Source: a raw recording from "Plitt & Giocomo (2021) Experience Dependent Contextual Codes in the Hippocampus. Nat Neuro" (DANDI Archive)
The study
Head-fixed mice run virtual-reality linear tracks whose appearance can be blended between two extremes (morph 0 and 1) while hippocampal CA1 is imaged. 'Rare morph' mice trained largely on the extremes, 'frequent morph' mice on all blends equally; the study asks how prior experience shapes CA1 representation of position and context.

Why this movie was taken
It is one of many recordings, an unselected excerpt that may be uneventful. Awake male rare-morph mouse R1 (CaMKII-cre); two-photon view of the CA1 pyramidal layer through a cannula. GCaMP6f in excitatory neurons brightens as calcium rises with firing. Left: fluorescence. Right: same field, rise above each pixel's clip median divided by local noise; active cells are bright spots, fine speckle is noise. 140 frames, 0-44.95 s, about 0.32 s apart, each averaging 5 raw frames, aligned and smoothed over neighbours, so fast events blur. Scale not recorded. Laps, all morph 1: 73 (to 1.2 s), 74 (2.8-21.4 s), 75 (23.2 s on). Rewards: 16.1 and 35.2 s. Licking: 16.1-18.3, 30.3-31.4, 35.1-38.2, 39.8-45.0 s. Running is fastest early in laps; near-stops around 16-18, 34-38 and 42-44 s.

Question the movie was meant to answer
Which cells become active, when, and does their activity relate to track position, running, reward or lap?

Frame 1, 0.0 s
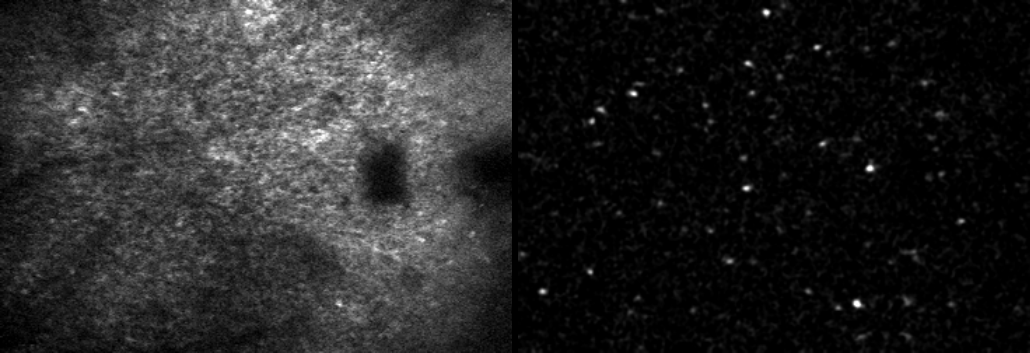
The sheet of tissue here is the CA1 pyramidal layer of the hippocampus, where densely packed excitatory neurons receive input mainly from CA3 and entorhinal cortex, while local inhibitory cells, not labelled here, keep most of them quiet. In other work, many of these neurons act as place cells: each fires in bursts as the animal crosses a particular stretch of track, so different sparse groups take turns as it runs. A burst opens voltage-gated calcium channels, and GCaMP6f reports the calcium rise, outlasting the spikes by some hundreds of milliseconds. The dense grainy fluorescence is indicator resting in many cell bodies and surrounding processes; the dark gaps are probably blood vessels or their shadows.

The mouse is finishing lap 73, and CA1 is already in a sparse active state. About a dozen scattered cells stand clearly above their own baselines, with several dimmer ones, while most of the layer is silent. The active cells lie far apart rather than in one patch, as expected where neighbouring neurons need not share place fields. They may be coding the track's end, but one frame cannot separate position from running or chance firing. Laps 74 and 75, in the same morph 1 environment, will test whether the same cells return at the same places.

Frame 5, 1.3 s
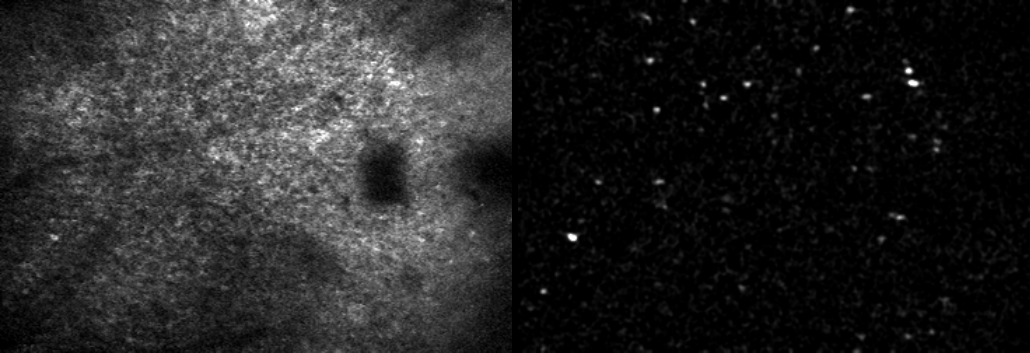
CA1 is handing its activity from one sparse group of cells to another as lap 73 ends. The strong cell beside the vessel-like gap stays high to 0.6 s, then fades almost to baseline by 1.3 s; most of the other cells bright at the start also fade, at different times. Their firing has probably stopped, leaving calcium to be pumped out and GCaMP6f to dim over several hundred milliseconds.

New cells replace them one by one. One on the far side of the gap begins rising at 0.6 s, and a close neighbour follows about 0.3 s later; the stagger suggests two separate cells. A distant cell across the field is strong by 1.0 s. Active cells can therefore also be neighbours here.

Because the turnover starts before the lap ends at 1.2 s, leaving the track cannot have triggered all of it. Successive place fields near the track's end would fit. Neither licking nor reward occurs here, and the mouse averages about 72 cm/s over these seconds, so a marked slowing is an unlikely cause.

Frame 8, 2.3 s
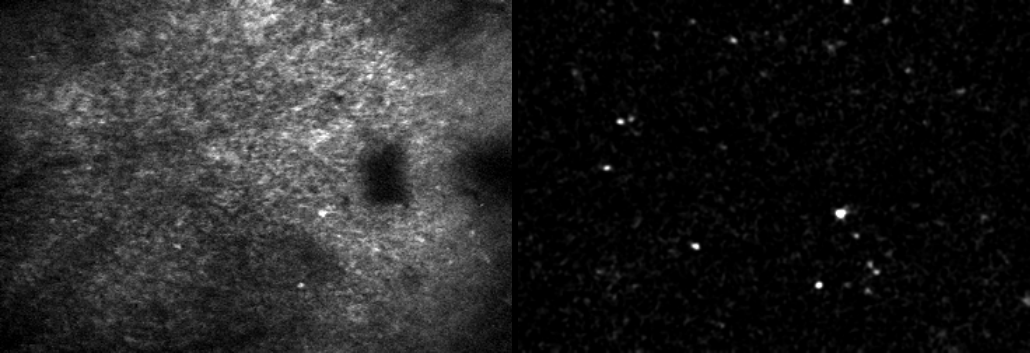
CA1 keeps passing activity between sparse groups even though the mouse is now between laps, so crossing a lap's stretch of track cannot by itself drive this turnover. The two neighbours beyond the gap fall silent one after the other: the first fades from 1.6 s while its partner stays strong to 1.9 s, and both are near baseline by 2.3 s. This stagger strengthens the reading that they are separate cells. The strong cell across the field also fades by 1.9 s.

Meanwhile a cell on the near side of the gap jumps from baseline at 1.6 s to strong at 1.9 s and brighter still at 2.3 s, probably a sustained burst loading it with calcium. Several scattered cells follow, most reaching clear brightness only at 2.3 s.

The staggered onsets argue against one field-wide synchronous burst. With no reward or licking, these cells may code the between-lap period, elapsed time or running; their return after lap 74 would support the first.

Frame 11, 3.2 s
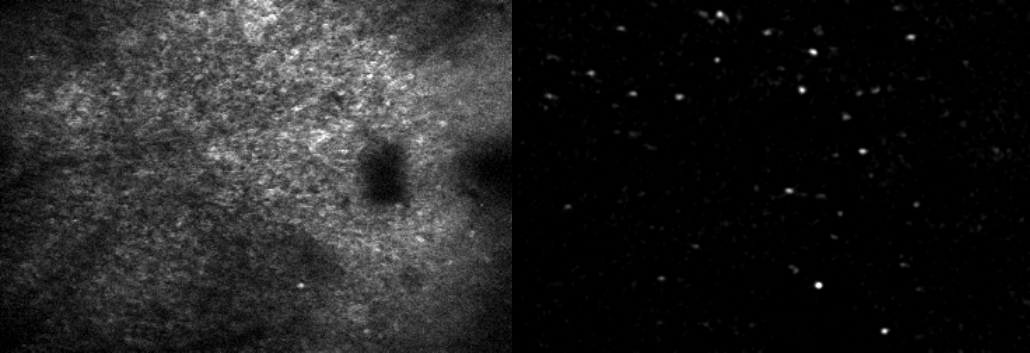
CA1 switches to a new, more widely spread set of cells as lap 74 begins at 2.8 s. The between-lap group shuts down cell by cell: the strong neuron near the gap holds to 2.6 s, dims at 2.9 s and is faint by 3.2 s, and the distant strong cell follows a similar course. This fits firing that has stopped and calcium being cleared. One neuron beyond them peaks later, near 2.9 s, and is still bright, so it bridges the lap boundary.

Many cells replace them, mostly in the upper half of the field. A few rise by 2.6 s, and one of these is already fading at 3.2 s; most brighten at 2.9-3.2 s. Probably these include place cells for the track's start, but the return of the visual scene could also recruit them. Faster running is a weaker explanation, because mean speed hardly changes across the boundary (72 then 74 cm/s). Temporal smoothing makes it uncertain whether the earliest truly preceded the lap, and slight movement in depth could contribute to the dimmer spots. Their return at 23.2 s, when lap 75 starts, would favour track position.

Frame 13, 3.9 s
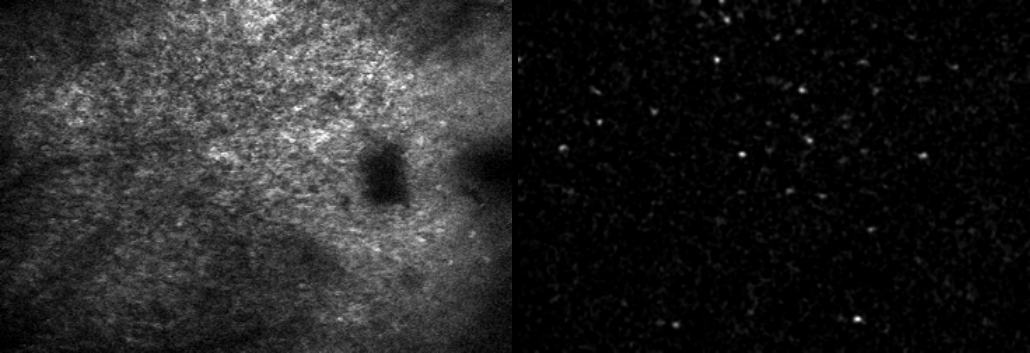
CA1 is already retiring the first cells of lap 74 about a second into it. The brightest, the lower-field neuron that came on between laps and bridged the start, loses most of its signal by 3.6 s and is gone by 3.9 s; it fits a field around the lap boundary rather than a response to the lap's onset. Several true lap-start cells fade more slowly: a pair of upper-field cells stays clear to 3.6 s, one then vanishing and the other only dimming. Such uneven declines suggest that firing stops at different moments, although burst size and calcium clearance also differ between cells.

Replacements arrive in sequence. One upper cell peaks near 3.6 s. Another, left of the gap, and one low in the field are faint at 3.6 s and strong at 3.9 s, the latter rising as a separate nearby cell fades. A few more appear only at 3.9 s. The finer field-wide speckle is noise, not broad recruitment.

Running is generally fast early in laps, so this turnover fits successive place fields better than a simple running signal, though changing speed or elapsed time could still contribute.

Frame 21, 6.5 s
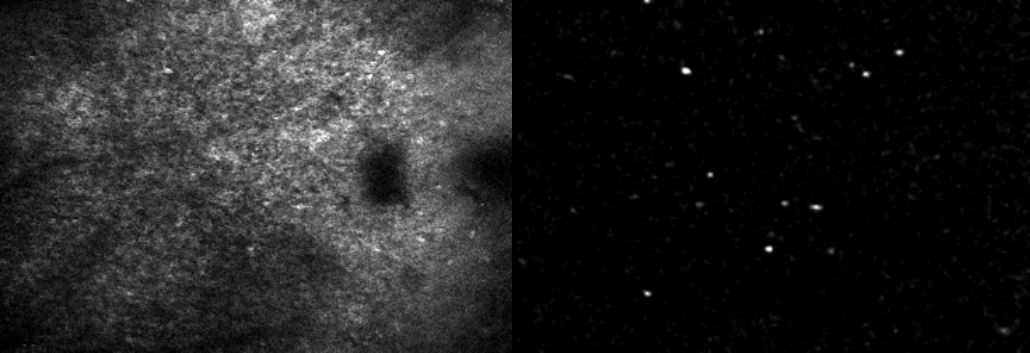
CA1 moves through at least three successive small groups of cells between about 1 and 3.7 s into lap 74, with no reward or licking to drive them. The cell left of the gap and the low one hold to 4.2 s, then are faint or gone by 4.9 s. By then two upper cells and one in the middle of the field are strong. The upper cells fade first. The middle cell is joined by two close neighbours at 5.2 s, begins to dim at 5.5 s while they stay bright, and all three are near baseline by 6.1 s. The three are therefore separate neurons with overlapping active periods, perhaps overlapping place fields.

An upper-field neuron, faint at 5.2 s, stays strong from 5.5 to 6.5 s and stands out even in raw fluorescence. It probably keeps bursting, since its calcium outlasts that of cells around it; a broad place field would do this. Other cells join by 6.1 s, and more at 6.5 s.

This orderly relay strengthens the place-field reading, but elapsed time would produce the same sequence within a single lap.

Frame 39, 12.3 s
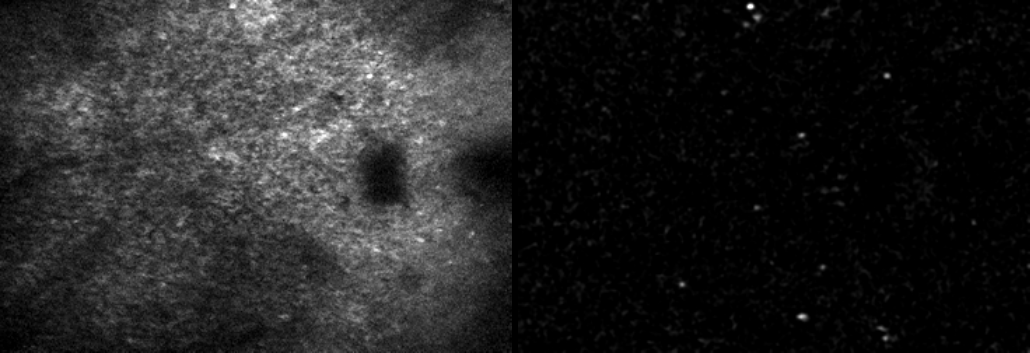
CA1 keeps relaying activity through small groups in mid-lap 74, but fewer cells are strong at once than near the lap's start. The long-lasting upper neuron is silent by 7.4 s, when two close neighbours in the upper field are both strong; a lower cell active at 6.5 s outlasts it. All three are near baseline by 8.4 s, replaced by three others, which have faded by 9.4 s.

Some cells now stay on longer. One below the gap is strong at 9.4 and 10.3 s and still faint at 11.3 s. Another, above the gap, is weak at 8.4 and 9.4 s, peaks at 10.3 s, then fades. A mid-field cell rises and falls around 11.3 s. By 12.3 s the strongest are new cells at the upper margin and low in the field.

Slower running could explain both features: the mouse crosses each field more slowly, and in other work CA1 firing often falls with speed. Reward and licking are still about 4 s away, so neither drives these bursts.

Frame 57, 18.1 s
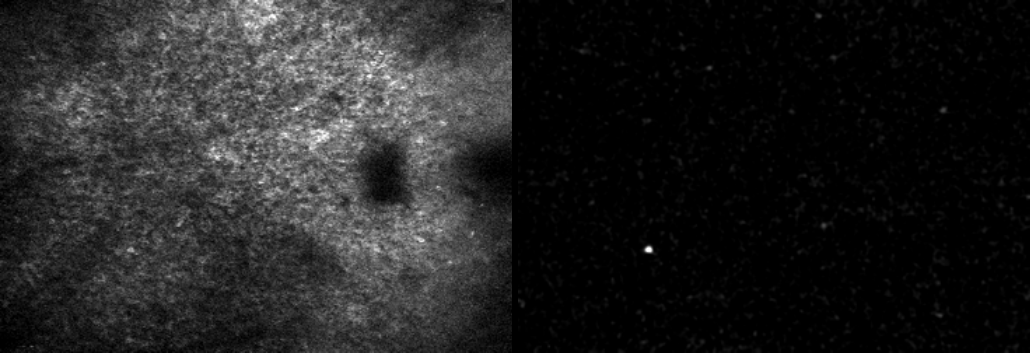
CA1 recruits a wider set of cells as the mouse nears reward, adds a brief second group around the reward itself, then falls almost silent, leaving one neuron strongly active. Two upper-field cells and one below the gap are strong at 13.3 s. The last stays strong at 14.2 s, and around a dozen or more scattered cells, mostly in the lower field, are on at 15.2 s.

Reward and licking begin at 16.1 s. At least six cells that had been quiet become strong between 16.2 and 16.8 s, several near the gap, and nearly all are gone by 18.1 s. They could be responding to reward, licking or halting, though smoothing blurs an order this close.

The persistent lower-field neuron is faint at 14.2 s, strong by 15.2 s, brightest near 16.2 s and still bright at 18.1 s, so it probably keeps bursting. Its rise precedes reward and licking, so neither started it. A place field at the stopping point would explain its persistence, but reward anticipation or slowing would too.

The general quiet begins about a second after the mouse halts and fits other work, in which CA1 place cells fire less at rest than while running, even inside their fields (PMC13400744).

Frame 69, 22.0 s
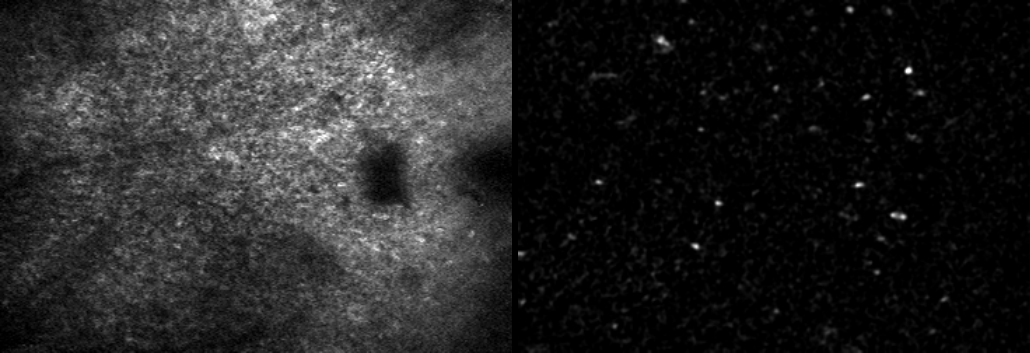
CA1 stays almost silent until the mouse leaves the reward site, then re-enters its relay as the animal runs out lap 74. The persistent lower-field neuron dims at 18.8 s and is faint by 19.4 s, soon after licking ends at 18.3 s. The mouse is still at about 382-383 cm until close to 20 s, so the neuron did not stop because its place was left behind; the end of licking or consumption fits better. A neuron near it, briefly on just after reward, becomes active from 19.4 s and stays strong to 20.7 s.

Only one to three cells stand out from 18.1 to 19.7 s. Recruitment starts at 20.0 s and about a dozen are on by 20.7 s, as the mouse accelerates to a mean of 66 cm/s. The quiet therefore lasts about as long as the pause itself.

The active set then turns over within about 0.6 s. Around the lap's end at 21.4 s, a distant cell and one of the pair beyond the gap, both active as lap 73 ended, are on again in the same spots. Their return favours coding of the track's end or the gap between laps, although running was fast both times. A near-gap cell on at 22.0 s is new: it lies apart from the strong between-lap cell seen earlier.

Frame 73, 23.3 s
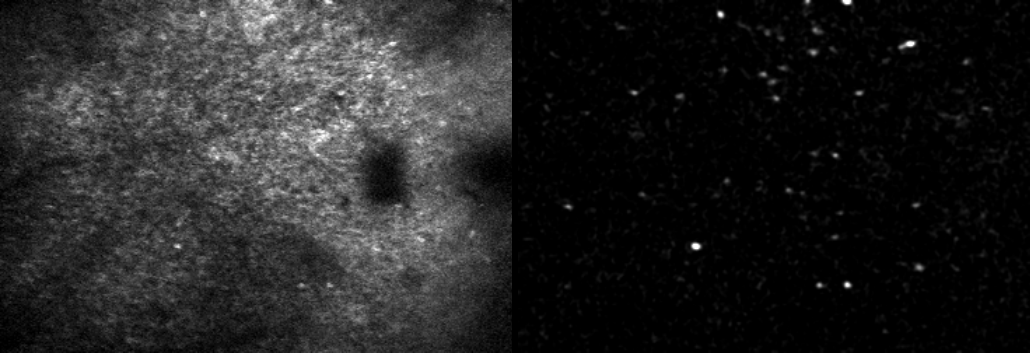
CA1 repeats part of its between-lap relay as lap 75 approaches, and the repeat is cell by cell. A lower-field neuron rises sharply at 22.3 s and stays bright, even in raw fluorescence, across the 23.2 s lap start. It occupies the same spot as the distant cell that peaked between laps 73 and 74. A second cell, low in the field, was the one that bridged the start of lap 74; it is clear again at 22.6-23.3 s. The earlier strong cell near the gap returns too, but only dimly, at 22.3-23.0 s. A brighter cell beside it, strong at 22.3-22.6 s and gone by 23.3 s, was silent the first time, so the ensemble is similar but not identical.

These cells come back about 20 s after their first bursts, close to the spacing of the two lap starts. That supports coding of the lap boundary or the gap between laps; fast running and time since the previous lap's end repeat as well.

Two adjacent upper cells, and two neighbours low in the field, each hand activity from one partner to the other while neighbouring spots hold position, so tissue movement is an unlikely cause. By 23.3 s several mostly dim upper-field cells join, resembling lap 74's opening but so far weaker.

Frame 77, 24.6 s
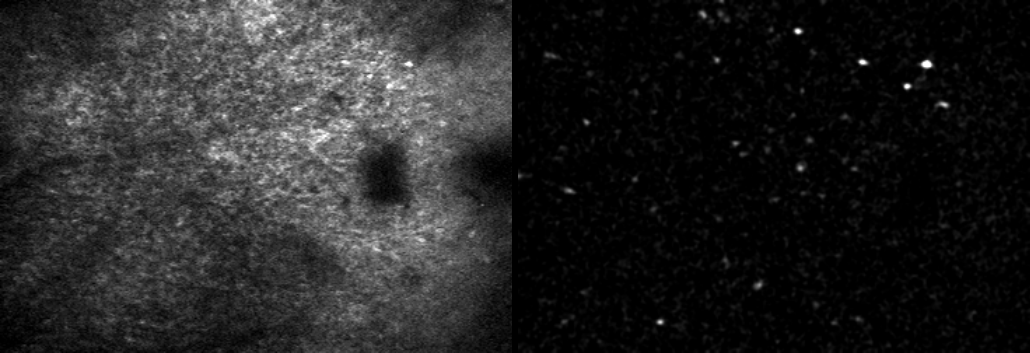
CA1 relays activity quickly through the first 1.4 s of lap 75, and several of the cells are those that opened lap 74. The lower-field neuron that carried over from the gap between laps collapses to faint by 23.6 s and is gone by 23.9 s, so its burst has probably ended. Two upper-field cells peak at 23.6-23.9 s, and a third is clearest at 24.3 s. All three sit in the spots of upper cells that peaked at 3.2-3.6 s, in the same order, and each returns 20.3-20.6 s later, against 20.4 s between lap starts. So they fire at the same stage of the lap, which is what place fields near the track's start predict; fast running and time since lap start repeat as closely.

Not everything repeats. A neuron toward the vessel side starts at 23.9 s and is strong by 24.3 s, followed by two close neighbours that become strong only at 24.6 s; none was clearly active at this stage of lap 74. The cells left of the gap, peaking at 23.9 s, and low in the field, strong at 24.6 s, are also in different spots from those active about a second into lap 74. No reward or licking occurs here.

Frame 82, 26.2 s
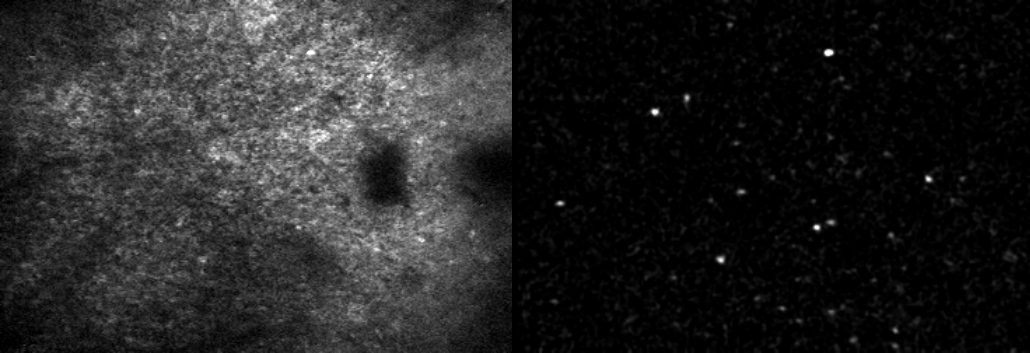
CA1 replaces its early-lap group with another sparse set between about 1.4 and 3 s into lap 75, again largely repeating lap 74. The three strong upper-field cells nearest the vessel side hold to 24.9 s, then fade together and are faint or gone by 25.2-25.5 s. Their firing has probably stopped, so their active periods overlap more than their staggered starts suggested.

Replacements join one by one. A cell farther from the gap is strong from 25.2 through 26.2 s, probably bursting repeatedly; the same spot was dimmer at 3.9-4.9 s. Beside the gap's far edge, one neuron peaks at 25.2 s and fades as its neighbour takes over by 25.9 s; other cells stay in place, so tissue movement is an unlikely cause.

An upper-field neuron switches on at 25.5 s and becomes bright even in raw fluorescence by 25.9 s. It sits exactly where one of the two upper cells strong at 4.9 s did. A mid-field cell active at 4.5-5.2 s also returns, at 25.5-26.5 s. The repeat comes about 0.7-1.1 s later after lap start than before, at roughly similar places (about 110-135 cm, then 160 cm). Repeated place fields fit, loosely timed; elapsed time and running are not excluded. Neither reward nor licking occurs here.

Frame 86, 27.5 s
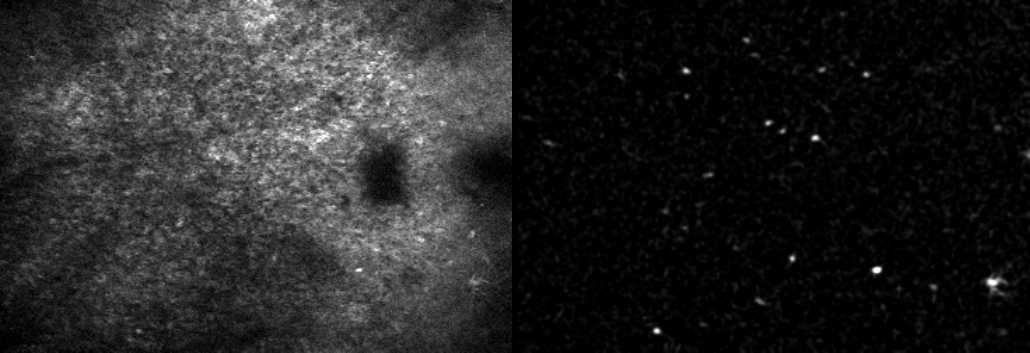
CA1 keeps relaying activity about 3 to 4.3 s into lap 75, and one neuron now reveals its branches. Near the lower field's edge, on the vessel side, a diffuse glow at 26.8 s becomes a bright, branching shape by 27.2 s that persists at 27.5 s, visible even in raw fluorescence. Calcium has probably risen in a cell body and nearby dendrites during a strong burst, unlike the compact somata elsewhere. Dendritic input or an astrocyte-like cell is possible, though CaMKII-cre expression favours an excitatory neuron.

The bright upper-field neuron dims at 26.5 s and is gone by 26.8 s, so its burst has probably ended. Farther from the gap, one neuron fades as its neighbour peaks at 26.5-26.8 s, and a third becomes strong by 27.5 s. That third cell lies in the spot of the long-lasting upper neuron of lap 74 (5.5-6.5 s), so the order of the two laps still agrees, with lap 75 running about a second later. Below the gap, one cell is clear at 26.5-26.8 s, then fades as another brightens from 27.2 s. No reward or licking accompanies these handovers; successive place fields fit, but time and running remain alternatives.

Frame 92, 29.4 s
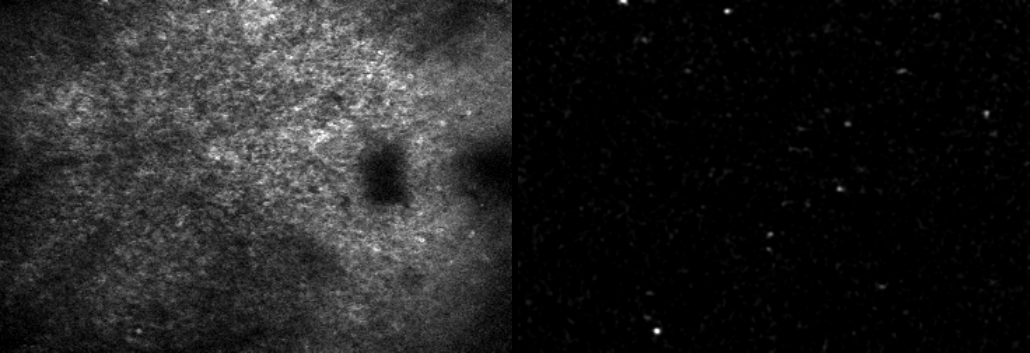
CA1 thins to fewer active cells about 4.3 to 6.2 s into lap 75, much as in mid-lap 74, and two neurons fire again before going quiet. The branching neuron dims at 27.8-28.1 s, re-brightens with its processes at 28.5 s, and is gone by 29.4 s. That quick rebound suggests a second burst and makes slow astrocyte calcium less likely. Low in the field, another neuron fades to faint by 28.1 s, then is strong again at 29.1-29.4 s. They rebound at different times, so tissue movement is a poor explanation; repeated bursts within one place field are possible.

Elsewhere the relay continues. The strong cell below the gap holds to 27.8 s and is gone by 28.5 s. One upper cell peaks at 28.1 s and another at 28.8 s. A mid-field cell is strong around 28.5 s, in the spot of one that was on near 6 s, so lap 74's sequence is still being followed, though less tightly. Two neighbours above the gap hand over between 28.5 and 29.1 s.

All this precedes the licking at 30.3 s, so licking did not drive it; position, running and elapsed time remain possible.

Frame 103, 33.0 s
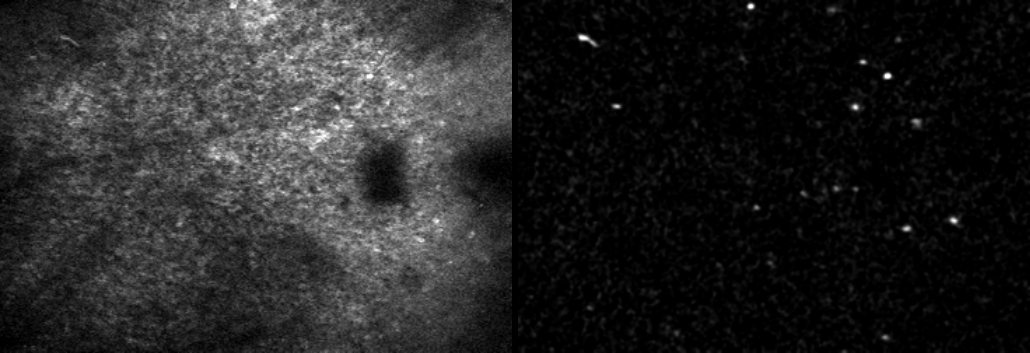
CA1 recovers from its mid-lap lull with a tight group of cells around the vessel-like gap, then returns to lap 74's sequence. One neuron at the gap's upper edge and two beyond its far edge are strong by 30.1 s, just before licking begins at 30.3 s, so licking probably did not start them, though smoothing blurs that order. The first and one far-edge cell stay bright to 31.0 s and are gone by 31.7 s, while the third fades earlier. None was strong on the same stretch in lap 74, when the mouse did not lick, so a fixed place field alone does not explain them; lick anticipation might. Low in the field, the twice-bursting neuron goes quiet as a close neighbour takes over by 30.7 s.

A mid-field cell becomes strong at 31.4 s and an upper-margin cell at 32.0 s. Both fired in this order in lap 74, at about 11.3 and 12.0 s, and each at nearly the same position: roughly 305-330 cm in both laps. Several upper-field cells join them. At 33.0 s a thin process near the upper margin lights up, visible even in raw fluorescence, probably a dendrite carrying calcium. Reward is still about 2 s away, so it drives none of this.

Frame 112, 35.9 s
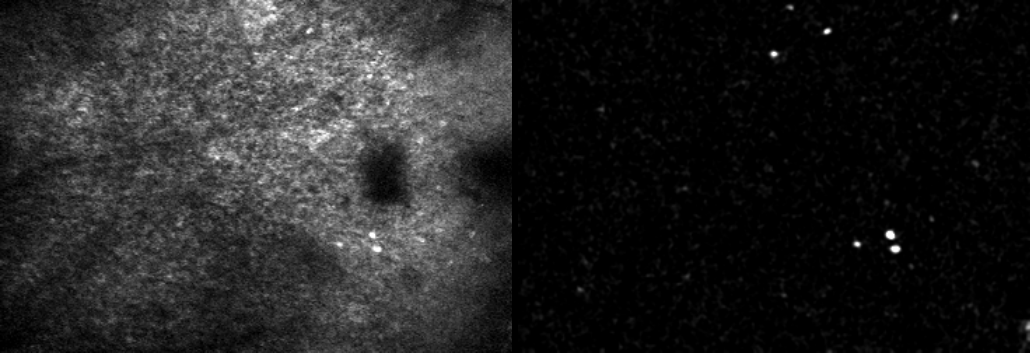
CA1 narrows its activity as the mouse slows into the second reward, and a small cluster below the gap takes over. The bright upper-field neuron holds to 34.3 s, dims at 34.9 s and is gone by 35.6 s. Below the gap, two cells strong at 33.6-34.0 s fade one after the other as two more appear by 34.9 s. The glowing process had mostly faded by 33.6 s, so its calcium signal was brief.

The new pair is on just before licking (35.1 s) and reward (35.2 s), though smoothing leaves that order uncertain, and one brightens further. A close neighbour, faint at 35.6 s, becomes strong by 35.9 s, and two upper-field cells also rise after reward, possibly driven by it.

Neither of the pair is lap 74's persistent stop neuron. That cell lies far across the lower field and only flickers dimly near 34.9 s, although reward and stopping have come again. The mouse has halted some 20 cm earlier, at about 361 rather than 383 cm, so a place field could explain its failure; a general reward or stopping signal would not. One upper-field cell does repeat, strong at 34.6-35.6 s as it was on the first approach to reward. The general thinning again accompanies stopping.

